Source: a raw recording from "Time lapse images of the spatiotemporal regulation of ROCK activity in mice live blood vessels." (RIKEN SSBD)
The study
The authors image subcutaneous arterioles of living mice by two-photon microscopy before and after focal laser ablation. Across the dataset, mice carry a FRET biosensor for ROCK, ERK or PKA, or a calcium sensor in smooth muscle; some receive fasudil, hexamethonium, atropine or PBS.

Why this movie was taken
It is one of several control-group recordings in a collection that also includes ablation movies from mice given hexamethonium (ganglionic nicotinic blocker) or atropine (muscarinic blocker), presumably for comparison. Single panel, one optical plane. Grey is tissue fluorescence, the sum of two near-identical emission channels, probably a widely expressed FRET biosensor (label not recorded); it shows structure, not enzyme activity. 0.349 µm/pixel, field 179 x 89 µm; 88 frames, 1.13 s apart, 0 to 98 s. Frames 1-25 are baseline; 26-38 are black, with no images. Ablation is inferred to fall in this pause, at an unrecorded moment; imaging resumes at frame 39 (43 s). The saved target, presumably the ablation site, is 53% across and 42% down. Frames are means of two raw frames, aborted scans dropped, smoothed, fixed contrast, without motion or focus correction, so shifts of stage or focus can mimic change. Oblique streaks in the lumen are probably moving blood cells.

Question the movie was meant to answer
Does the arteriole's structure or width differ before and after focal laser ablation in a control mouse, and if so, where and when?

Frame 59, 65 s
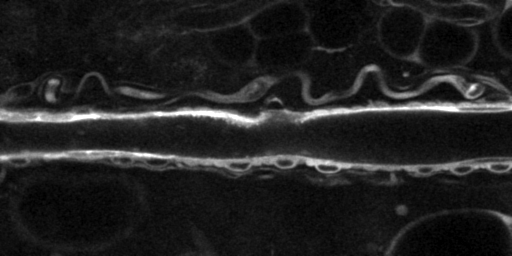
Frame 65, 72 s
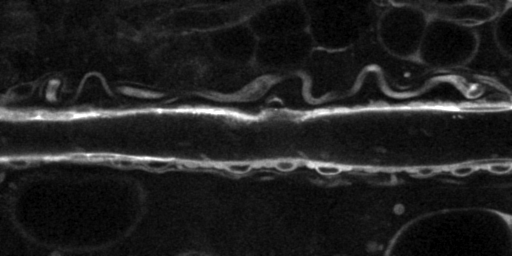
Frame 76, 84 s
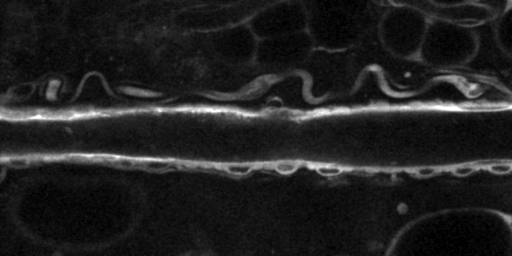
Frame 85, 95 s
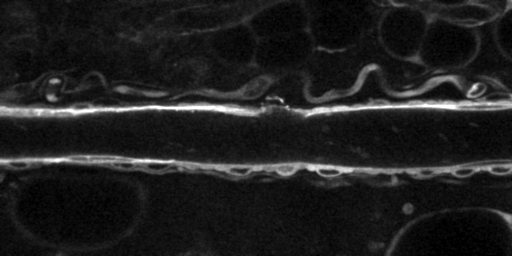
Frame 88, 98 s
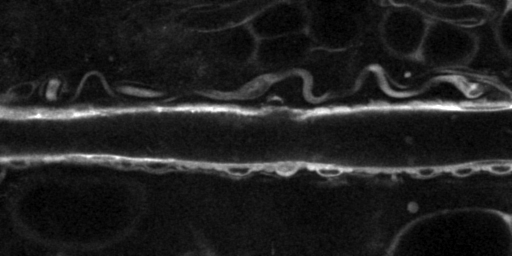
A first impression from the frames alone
One muscle nucleus across the lumen fills with sensor, possibly the nucleus of the very cell that was hit. Seen: this nucleus stays dark during constriction, then brightens progressively from about 65-72 s to nearly its rim brightness by 98 s, while adjacent nuclei stay dark through the same plane shifts. Established: arteriolar smooth muscle cells wrap around the vessel, so a cell injured on the target side can have its nucleus on the opposite side. Inference: injury may have spread around one cell rather than across the lumen. Filling over tens of seconds could mean a leaky nuclear envelope, or failed nuclear export of a cytoplasm-targeted sensor as energy or the Ran gradient collapses. The wall there still contracted and later relaxed, so sensor exclusion failed after the mechanical response began.

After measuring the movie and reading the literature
Muscle nucleus opposite laser wound fills with sensor
After a laser wounded one side of a small artery, one muscle nucleus on the opposite side, out of six followed, slowly filled with fluorescent sensor after the wall beside it had dimmed, which may mean that damage travelled around the vessel inside one injured cell, though this was clear in only one recording.

What could not be tested comes first: no z-stack, mosaic label or DNA dye shows which cell owns the nucleus or whether it is dying, and the one partial repeat speaks partly against the idea.

Arteriolar muscle cells wrap around the vessel (established), so a wound on one wall could injure a cell whose nucleus lies on the other. The first reader proposed this for one brightening nucleus. The brightening is real: 1 of 6 tracked muscle nuclei (N2) rose from 18 at 65.5 s to 83 at 98 s, with onset at 65.8±0.6 s, while five others changed by about 3 units or less. Focus jitter is not the cause by itself. Sorted by a neighbour that toggles with the plane, N2 rises in both sets, and a plane jump moves it by about 10 of 60 units. Averaging and smoothing treat all six nuclei alike and cannot single one out.

Before filling, the cell region dimmed. N2's rim fell from 131 to 80 in the first eight seconds after imaging resumed, while the next nucleus's rim held at 101-104; the flanks roughly halved against baseline and stayed low. The dimmed segment lies opposite the gap in the target wall, and the wall to its right did not dim. Local loss followed by nuclear entry fits an injured cell.

Several measurements count against a simple version. N2's rim later doubled, passing its baseline level; at the baseline core-to-rim ratio that would give a core of about 50, so blur or rolling could supply roughly half of the rise. N1's rim also dipped for a time. N3's flank fell during re-opening and swings with focus, so flank timing is uncertain. The stripes may include endothelium.

Of five other movies, only hexamethonium 4b shows far-wall nuclei near the target. One of two brightened soon after imaging resumed (core 24-34 to about 44), under focus drift; the one closer to the target stayed at 16-26. Between the two movies, 1 of 2 well-aligned far-wall nuclei filled. The other four offered no clear test by eye.

The source paper was not found. The nearest paper opened shows nuclear leakage in cultured cells when a laser hits the envelope itself. What is left as new is filling on the far side of a living arteriole. I hold loss of nuclear exclusion in an injured cell at 0.7 and the very cell hit at 0.45. Membrane leak, envelope leak and export failure are all untested.

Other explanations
(a) Optical: cell rolling, plane change or blur of a brightening rim. For: the vessel was re-dilating and the rim doubled. Against: nuclear outline persists, rise in both focus states, five neighbours flat, core exceeds what the baseline core/rim ratio predicts. As the whole cause about 0.2; as a contributor likely.
(b) A separate injury of a far-wall cell: scattered laser energy, wall contact during closure, blood-borne factors, or endothelial damage. For: 4b's filled nucleus was not the best aligned. Against: closure involved far more wall than the dimmed segment. About 0.25; compatible with lost exclusion.
(c) Regulated translocation in a living cell. Against: it follows local dimming in one cell only. About 0.05.
(d) Autofluorescence or a pH/FRET brightness change; summed channels cannot exclude it. About 0.05.

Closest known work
Nearest opened: PMC9617480 (passages read): a 405-nm laser on the nuclear envelope of cultured cells makes a nuclear-targeted protein leak out over about 3 minutes of imaging. Same: laser injury and barrier loss on a similar time scale. Different: the envelope itself was hit, in culture, and proteins leaked out.
PMC7184752 (passages; abstract): review of nuclear envelope permeability in apoptosis. Same: barrier failure in stressed cells. Different: no acute wound, no vessel; the example read was 15-24 h after cisplatin.
PMC7529418 (abstract only): nuclear membrane ruptures mix nuclear and cytoplasmic contents, with lamin deficiency.
PMC9722793 (one Methods passage): necroptosis FRET mouse under two-photon imaging; nothing on this in the passage.
PMC4188025 (abstract only): FRET calcium imaging of ear-arteriole muscle; no ablation in the abstract.
Left as new: nuclear filling on the far side of a living arteriole from the wound, in 1 clear case.

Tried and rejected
An ellipse tracker failed; template tracking replaced it. Automatic lumen widths jumped between 3.5 and 14 um at one column and are not used. Wall kymographs during closure mix both walls, so stripe conclusions use frames after 57. N1's rim also dipped during constriction (68 to about 50, then recovered to about 65), so rim dimming by itself is not unique to N2; the lasting flank loss and core filling are. A pale round nucleus in control 2a was pale when first seen. Bright far-wall blobs in atropine 4c are about 110 px from the target and bright soon after imaging resumes; not counted. No search was left for energy loss and pore permeability.
Processing: frames are means of two raw frames, smoothed, at fixed contrast. These blur rim into core but act equally on all six nuclei, so they cannot select one; they can inflate its rise as its rim brightens. One optical plane, no projection.

